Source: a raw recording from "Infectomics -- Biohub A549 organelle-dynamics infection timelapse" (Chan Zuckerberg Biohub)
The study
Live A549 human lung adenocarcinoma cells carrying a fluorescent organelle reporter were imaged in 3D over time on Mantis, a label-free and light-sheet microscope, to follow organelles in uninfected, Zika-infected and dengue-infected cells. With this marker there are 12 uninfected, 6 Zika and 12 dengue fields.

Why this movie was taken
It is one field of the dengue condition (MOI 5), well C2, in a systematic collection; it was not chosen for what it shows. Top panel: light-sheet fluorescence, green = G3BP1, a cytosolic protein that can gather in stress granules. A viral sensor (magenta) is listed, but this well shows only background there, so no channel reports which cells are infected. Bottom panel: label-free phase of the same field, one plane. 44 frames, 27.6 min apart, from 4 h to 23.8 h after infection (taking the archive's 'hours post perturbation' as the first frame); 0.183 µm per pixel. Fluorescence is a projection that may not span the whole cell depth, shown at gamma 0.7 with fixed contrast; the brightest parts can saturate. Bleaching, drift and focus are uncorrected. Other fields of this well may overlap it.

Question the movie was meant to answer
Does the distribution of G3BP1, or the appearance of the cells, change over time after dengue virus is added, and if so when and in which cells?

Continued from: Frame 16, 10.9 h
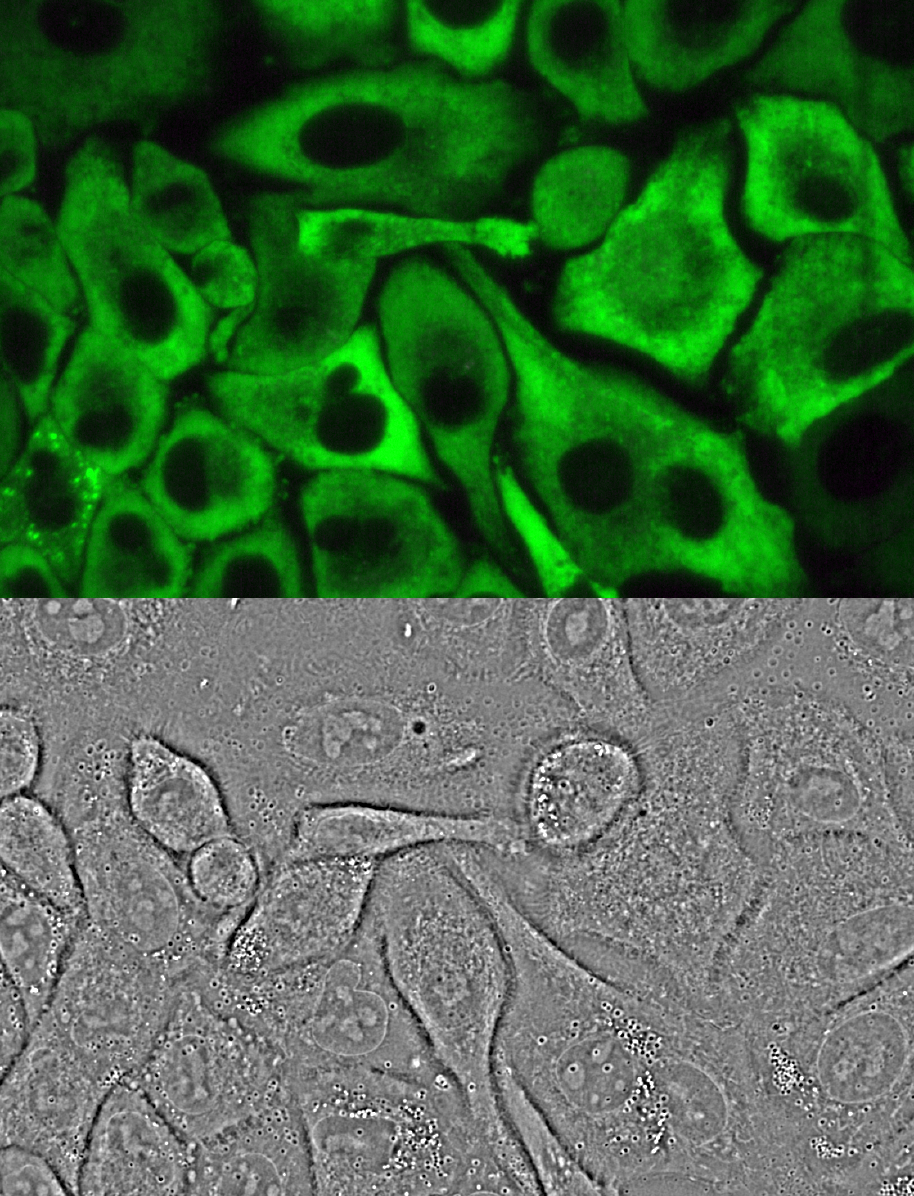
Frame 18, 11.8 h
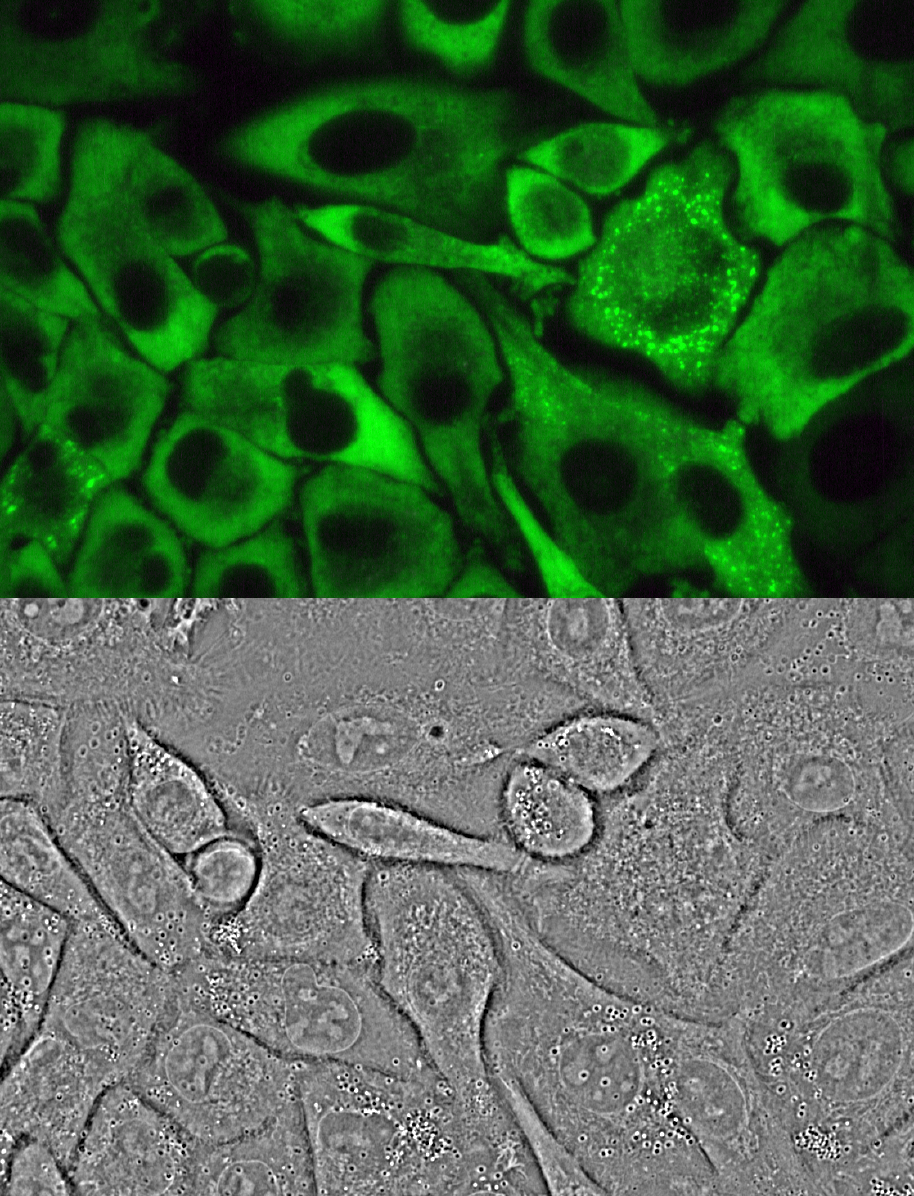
G3BP1 has condensed in two of the broadest spread cells, giving the strongest granule response so far. The large cell at right, diffuse at 11.4 h, now holds dozens of bright foci in its outer cytoplasm, and the dimmer background between them fits recruitment from the cytosol. The neighbouring area containing two nuclei shows only a few specks at 11.4 h, then many fine ones, so it probably began slightly earlier but condensed less. Both regions stay spread, suggesting translational arrest rather than death. With the lower-left cell still granular after almost two hours, responses now overlap in time, though most cells remain diffuse and dengue sensing is unproven.

The granule-rich sphere has divided, confirming mitosis. Its daughters, separate at 11.4 h, are now elongating, and their nuclei are only partly cleared of G3BP1, consistent with recent envelope reassembly. The small re-rounded cell shows a G3BP1 rim around a depleted interior, probably a nucleus filling most of it, which argues against mitosis.

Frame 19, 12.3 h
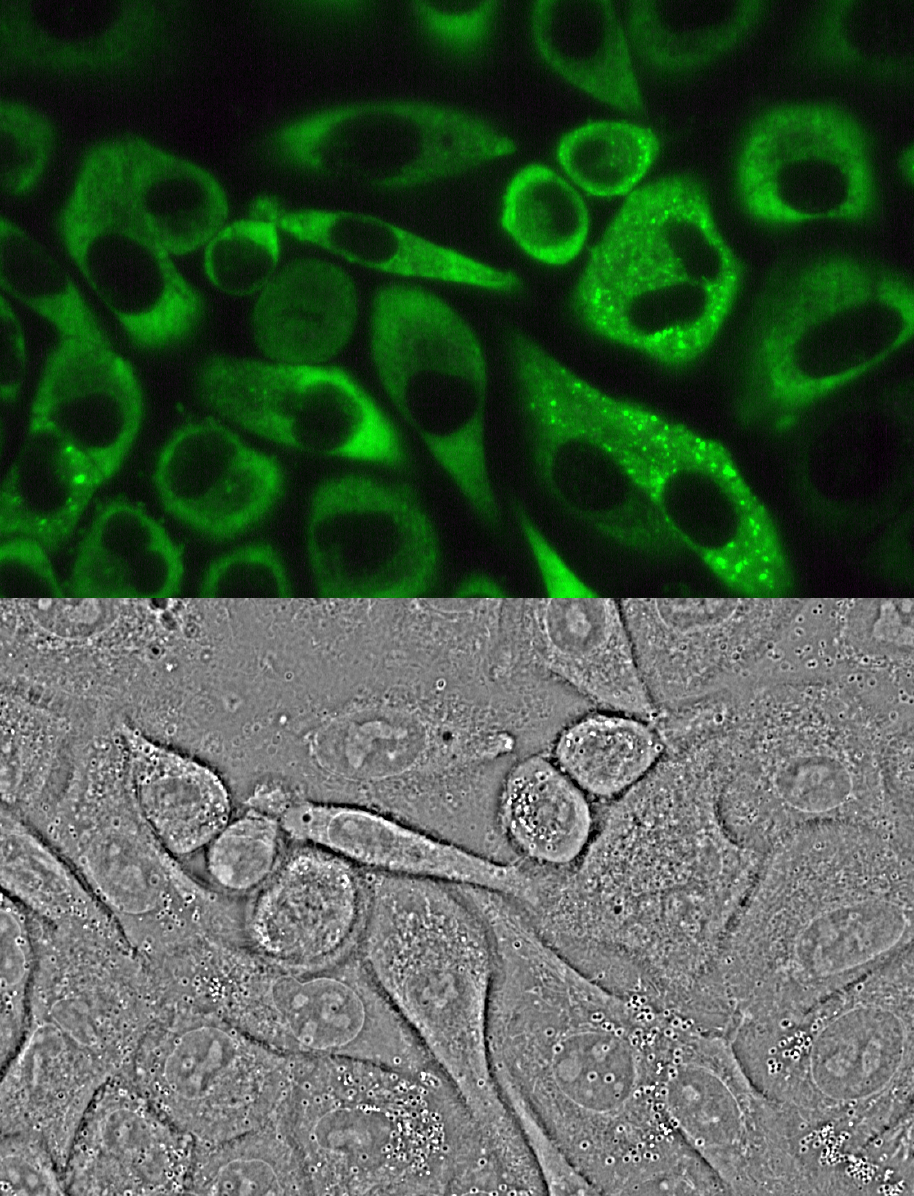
G3BP1 condensation persists and has probably reached another cell. One of the two newborn daughters, smooth at 11.8 h, now carries small foci in its cytoplasmic rim while its sister at the same height stays diffuse, so even cells with the same mother can respond differently. Both daughters are rounder again, with clearer G3BP1-poor nuclei. In the area with two nuclei, foci are larger and brighter, mostly around one nucleus, and a boundary is now apparent between them; these are probably two overlapping cells, one responding more strongly.

The fluorescence appears to sample a higher level, since outlines shrink while phase still shows spread cells. Fewer foci in the large right cell and the lower-left cell therefore cannot be read as dissolution, and the daughter's foci may have been present slightly earlier. The large cell now reveals two G3BP1-free compartments, probably two nuclei or one lobed nucleus.

A dim, previously spread cell beside the small re-rounded cell is in mitosis: it has become a sphere with diffuse G3BP1, crossed by a narrow G3BP1-poor bar, probably the chromosomes lined up at metaphase. The small cell now abuts bleb-like protrusions, which keep early death possible.

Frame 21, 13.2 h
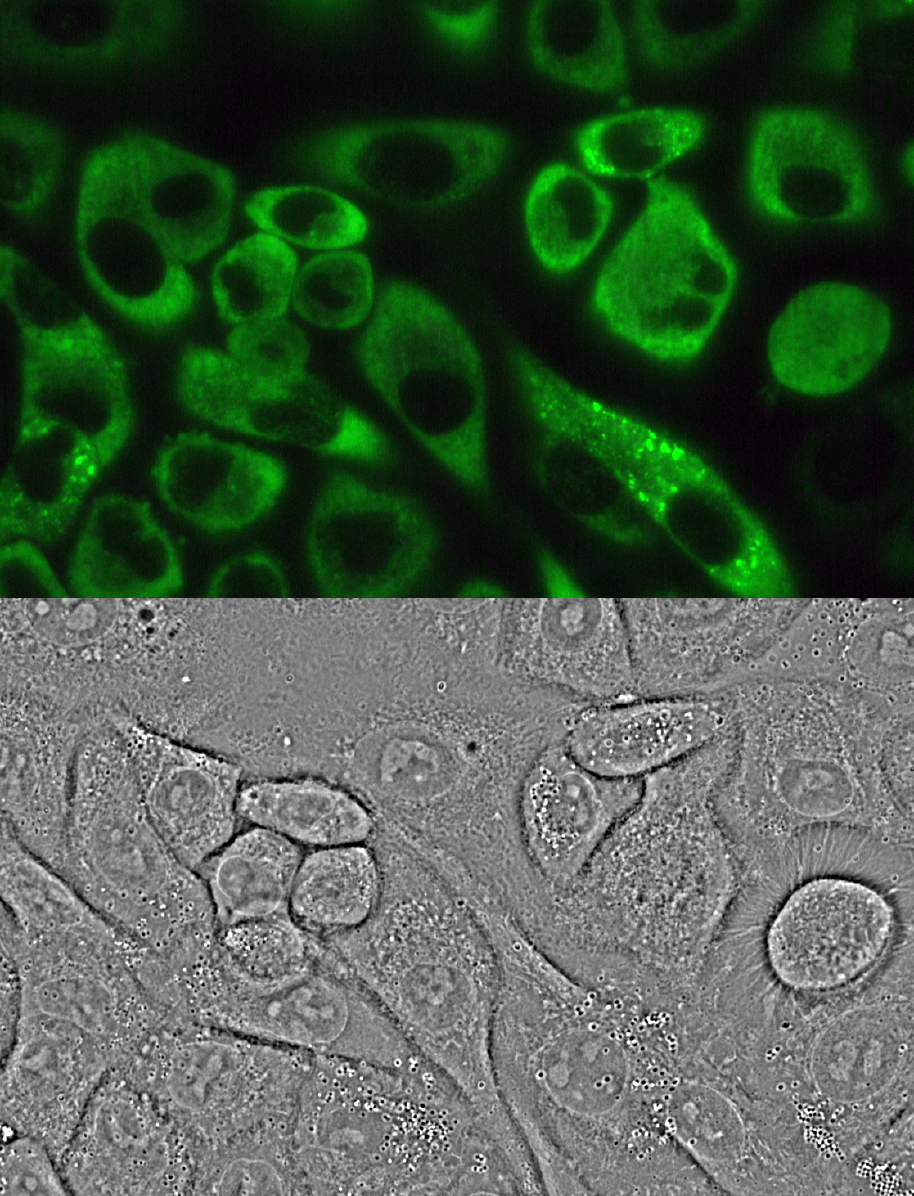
The large right cell has dissolved its G3BP1 granules within one frame: foci still dotted its cytoplasm at 12.3 h, but by 12.7 h G3BP1 is smooth throughout, about an hour after they appeared. The adjacent cell keeps its foci in the same projection, so this is real dissolution, probably as translation resumes, though viral suppression is possible. That neighbour's foci become fewer, larger and clustered by 13.2 h, as if fusing. The lower-left cell remains granular after more than three hours, and the responding daughter's foci enlarge while its sister stays diffuse. Granule lifetime is therefore also cell-specific.

Mitosis continues: the dim sphere has divided by 12.7 h, and its daughters have G3BP1-poor nuclei by 13.2 h. A broad cell at far right, still spread at 12.7 h, is now a sphere filled with G3BP1, probably entering mitosis, with radiating retraction fibres still tethering it. The small re-rounded cell is larger with a clear nucleus, weakening the early-death idea, while its spindle-shaped sister has retracted into an oval.

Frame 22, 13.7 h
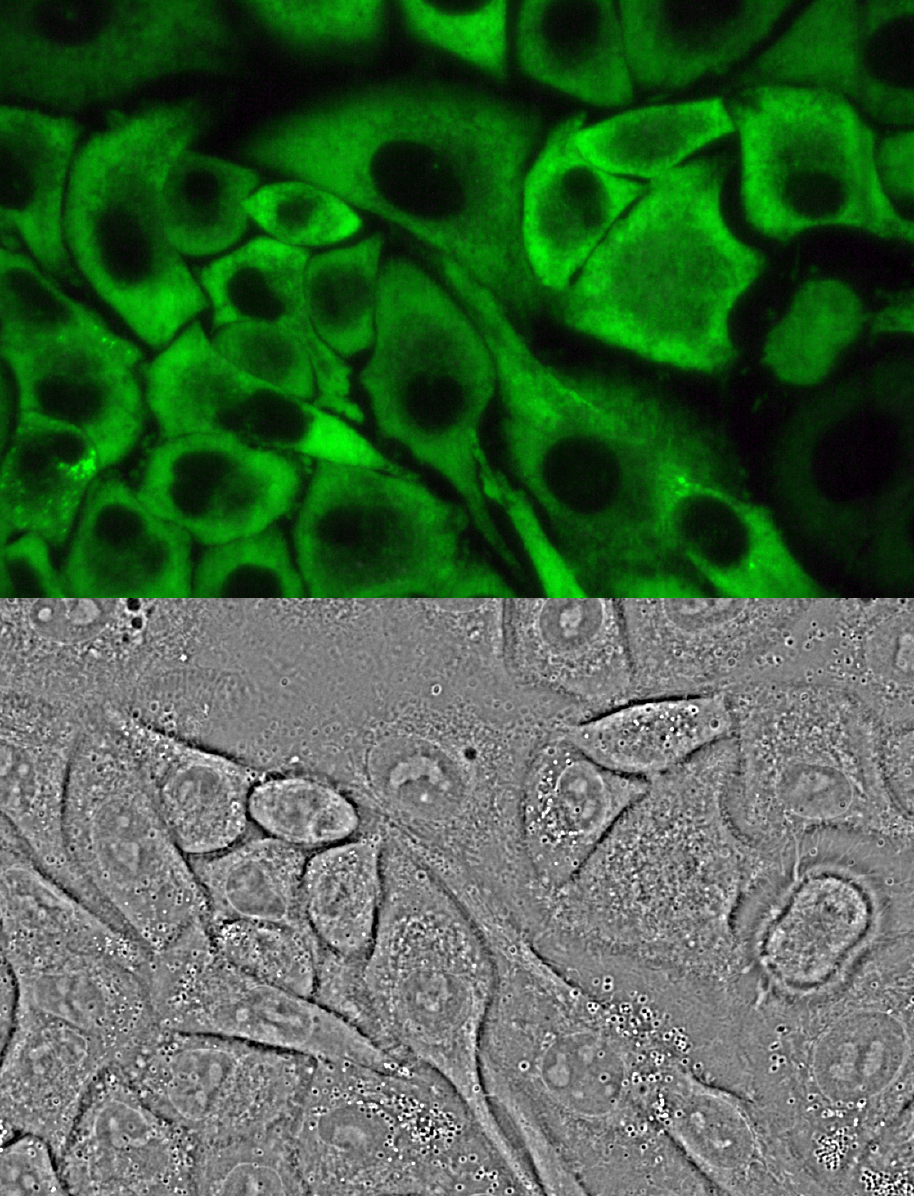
The broad cell at far right is probably beginning to divide. The sphere has elongated and is slightly narrowed at its middle in phase, as in late anaphase or early furrowing, and only a few thick retraction fibres still tether it. G3BP1 remains diffuse through its interior, with no nuclei re-formed yet.

The other cells' apparent expansion in G3BP1 is mostly a return to a lower sampled level, since phase shows them already spread. At this level the large right cell is still smooth, which supports true granule dissolution there. The responding daughter now looks diffuse, and the strongly granular neighbour keeps only a small cluster beside its nucleus. That neighbour showed many fine foci at a comparable level at 11.8 h, so partial dissolution is likely, although granules higher up could be missed. The lower-left cell still holds bright foci beside its nucleus, so its condensation has lasted nearly four hours.

One rounded cell in the central cluster has spread against its neighbours, consistent with re-adhesion.

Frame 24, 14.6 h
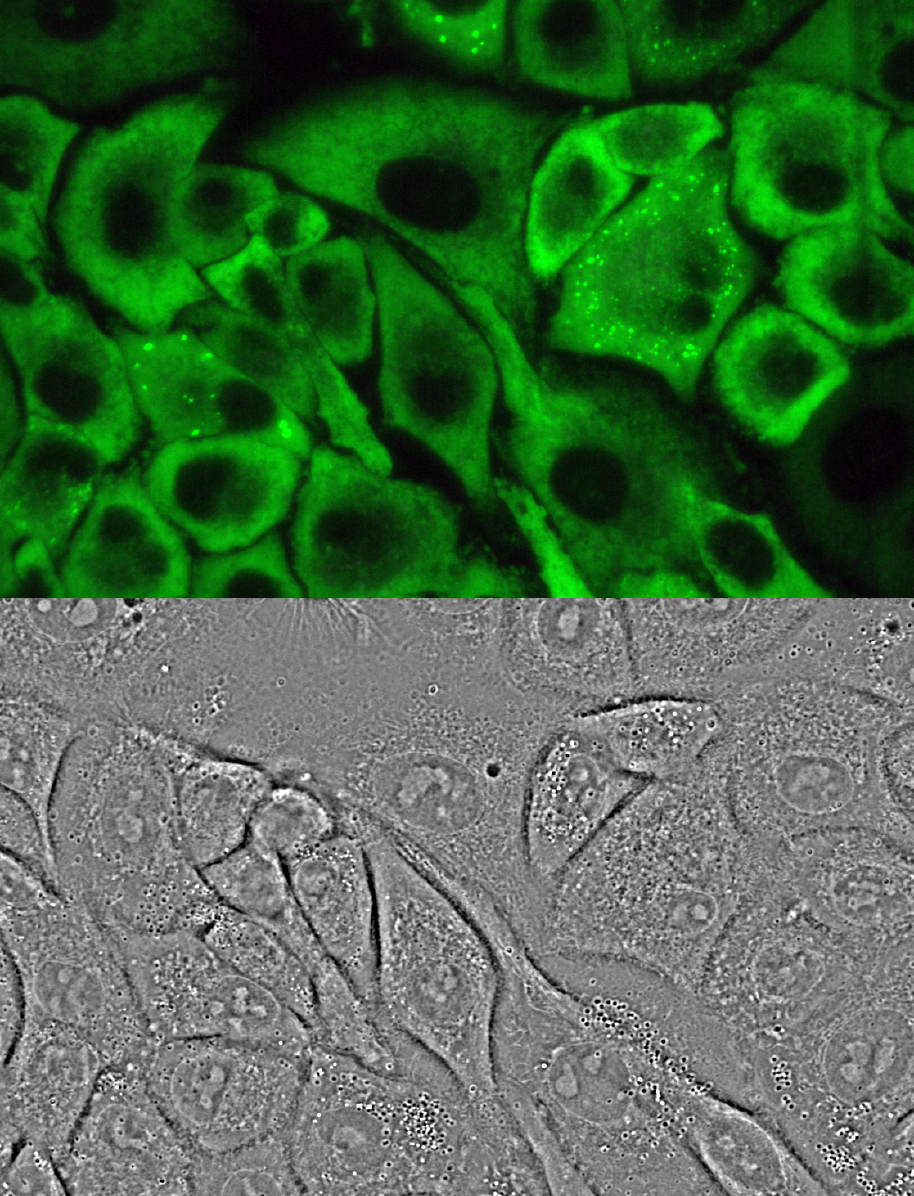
G3BP1 condensation has become cyclic in at least one cell. The large right cell stays smooth through 14.1 h, then holds dozens of peripheral foci at 14.6 h, about two hours after its first set dissolved, and its cytoplasm dims as if G3BP1 were recruited again. In interferon-treated liver cells infected with hepatitis C virus, phosphorylation of eIF2α, opposed by GADD34, makes stress granules assemble and dissolve in cycles (PMC4996823). Dengue gave only few, sporadic cycles in liver cells and otherwise suppressed granules (PMC5225315), so whether this cell is infected stays open.

Responses also spread to more cells. The elongated bright cell with the lobed nucleus, in the lower-left cluster, forms foci by 14.1 h while retracting its bright tail, and two cells at the top edge become granular, one by 14.1 h and one by 14.6 h. Meanwhile the lower-left cell's foci fade after nearly five hours, and the lower-right neighbour's last cluster has gone, supporting its dissolution.

The far-right sphere has divided: by 14.1 h two daughters have G3BP1-poor nuclei, and by 14.6 h they have spread against neighbours, their G3BP1 diffuse.

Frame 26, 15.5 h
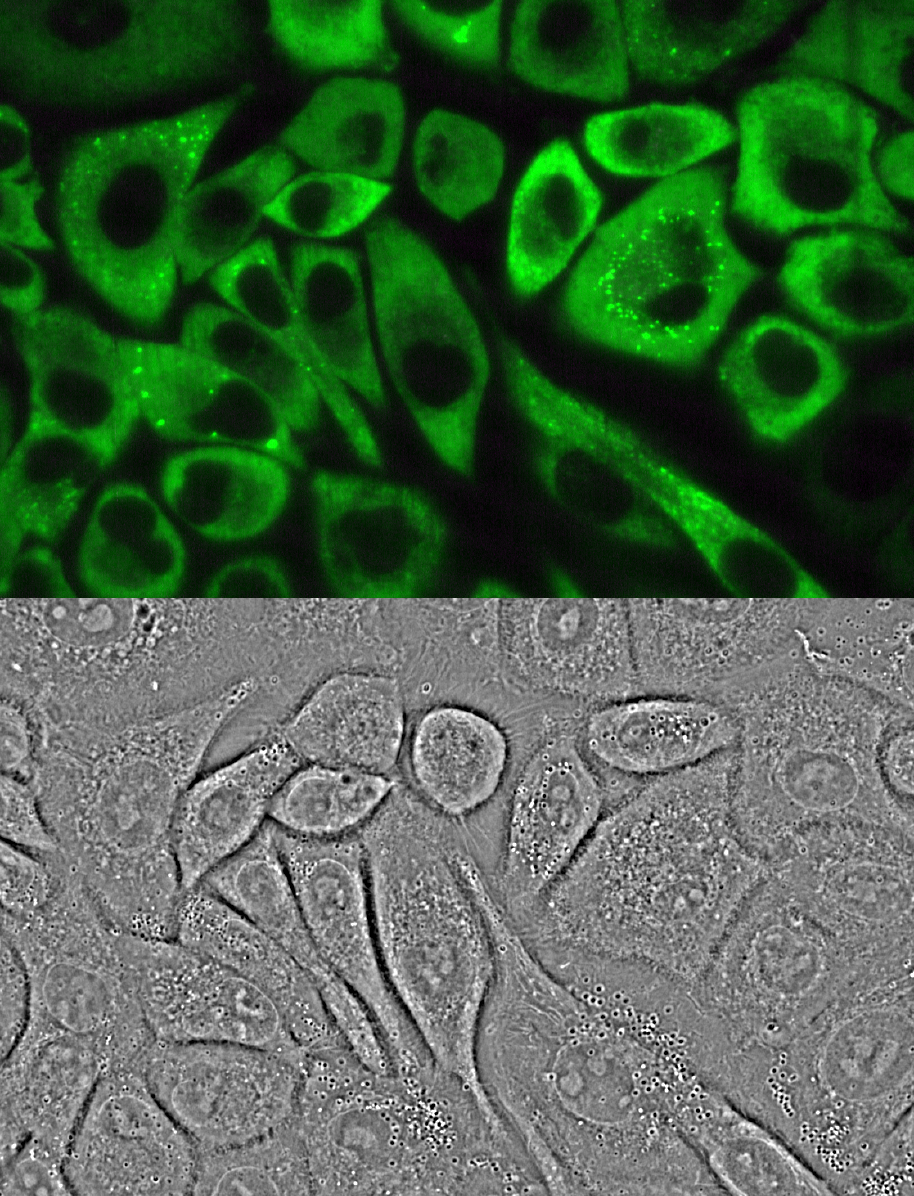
Stress-granule-like condensation is spreading while some cells still divide. The crescent-shaped cell at upper left stays diffuse at 15.1 h but holds many fine G3BP1 foci by 15.5 h. The lower-right neighbour, whose first foci had dissolved by about 14.6 h, condenses G3BP1 again, with a few specks near its nucleus at 15.1 h and many by 15.5 h, so a second cell now shows repeated assembly. Such abrupt, asynchronous onset suggests that each cell crosses its own stress threshold; dengue sensing is possible but unproven. The large right cell keeps its second set of foci for about an hour, now nearer its nuclei. Transport along microtubules could draw them inward, but a higher sampled level, which shrinks outlines at 15.5 h, could also explain it.

The broad, smooth cell at top centre divides quickly: by 15.1 h it has partly retracted, leaving retraction fibres, with G3BP1 filling its nuclear space, and by 15.5 h two cells with partly cleared nuclei replace it. Nearby, a small cell rounds at 15.1 h, then respreads as one spindle with one nucleus, so this was probably transient loss of adhesion.

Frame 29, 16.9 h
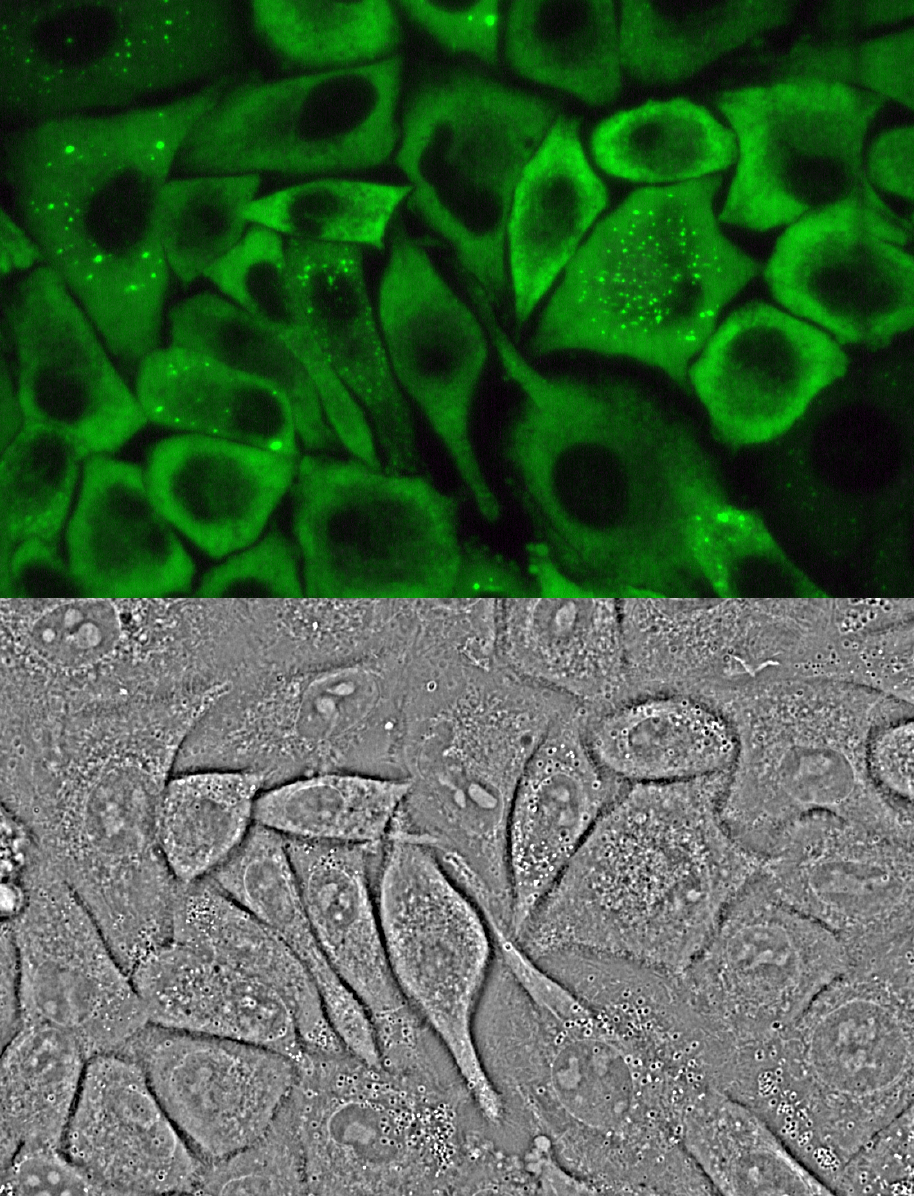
G3BP1 condensation is reaching more cells while existing granules mature. A narrow cell in the central-left cluster is still smooth at 16.0 h but holds many foci around its nucleus by 16.4 h, the large, dim upper-left corner cell becomes speckled over the same interval, and the dim far-right cell follows by 16.9 h. In the crescent-shaped cell, many fine foci become fewer and larger and its cytoplasm dims, consistent with fusion and continued recruitment of G3BP1. Dengue sensing could drive this later cluster of responses, but infection remains unproven.

The large right cell has kept its second set of foci for over two hours, longer than its first. They remain near the nuclei although the cell's outline is broad again, which favours real inward movement.

The two top-centre cells flatten by 16.0 h with clear nuclei and diffuse G3BP1, confirming division; one has a lobed nucleus. The lower-right neighbour keeps its second set of foci around its nucleus, while its larger, smooth neighbour sends a thin process alongside. At the left edge a cell has retracted over fresh fibres at 16.0 h and is a mass of refractile blebs by 16.4 h, probably dying mostly out of view; its visible edge held no foci.

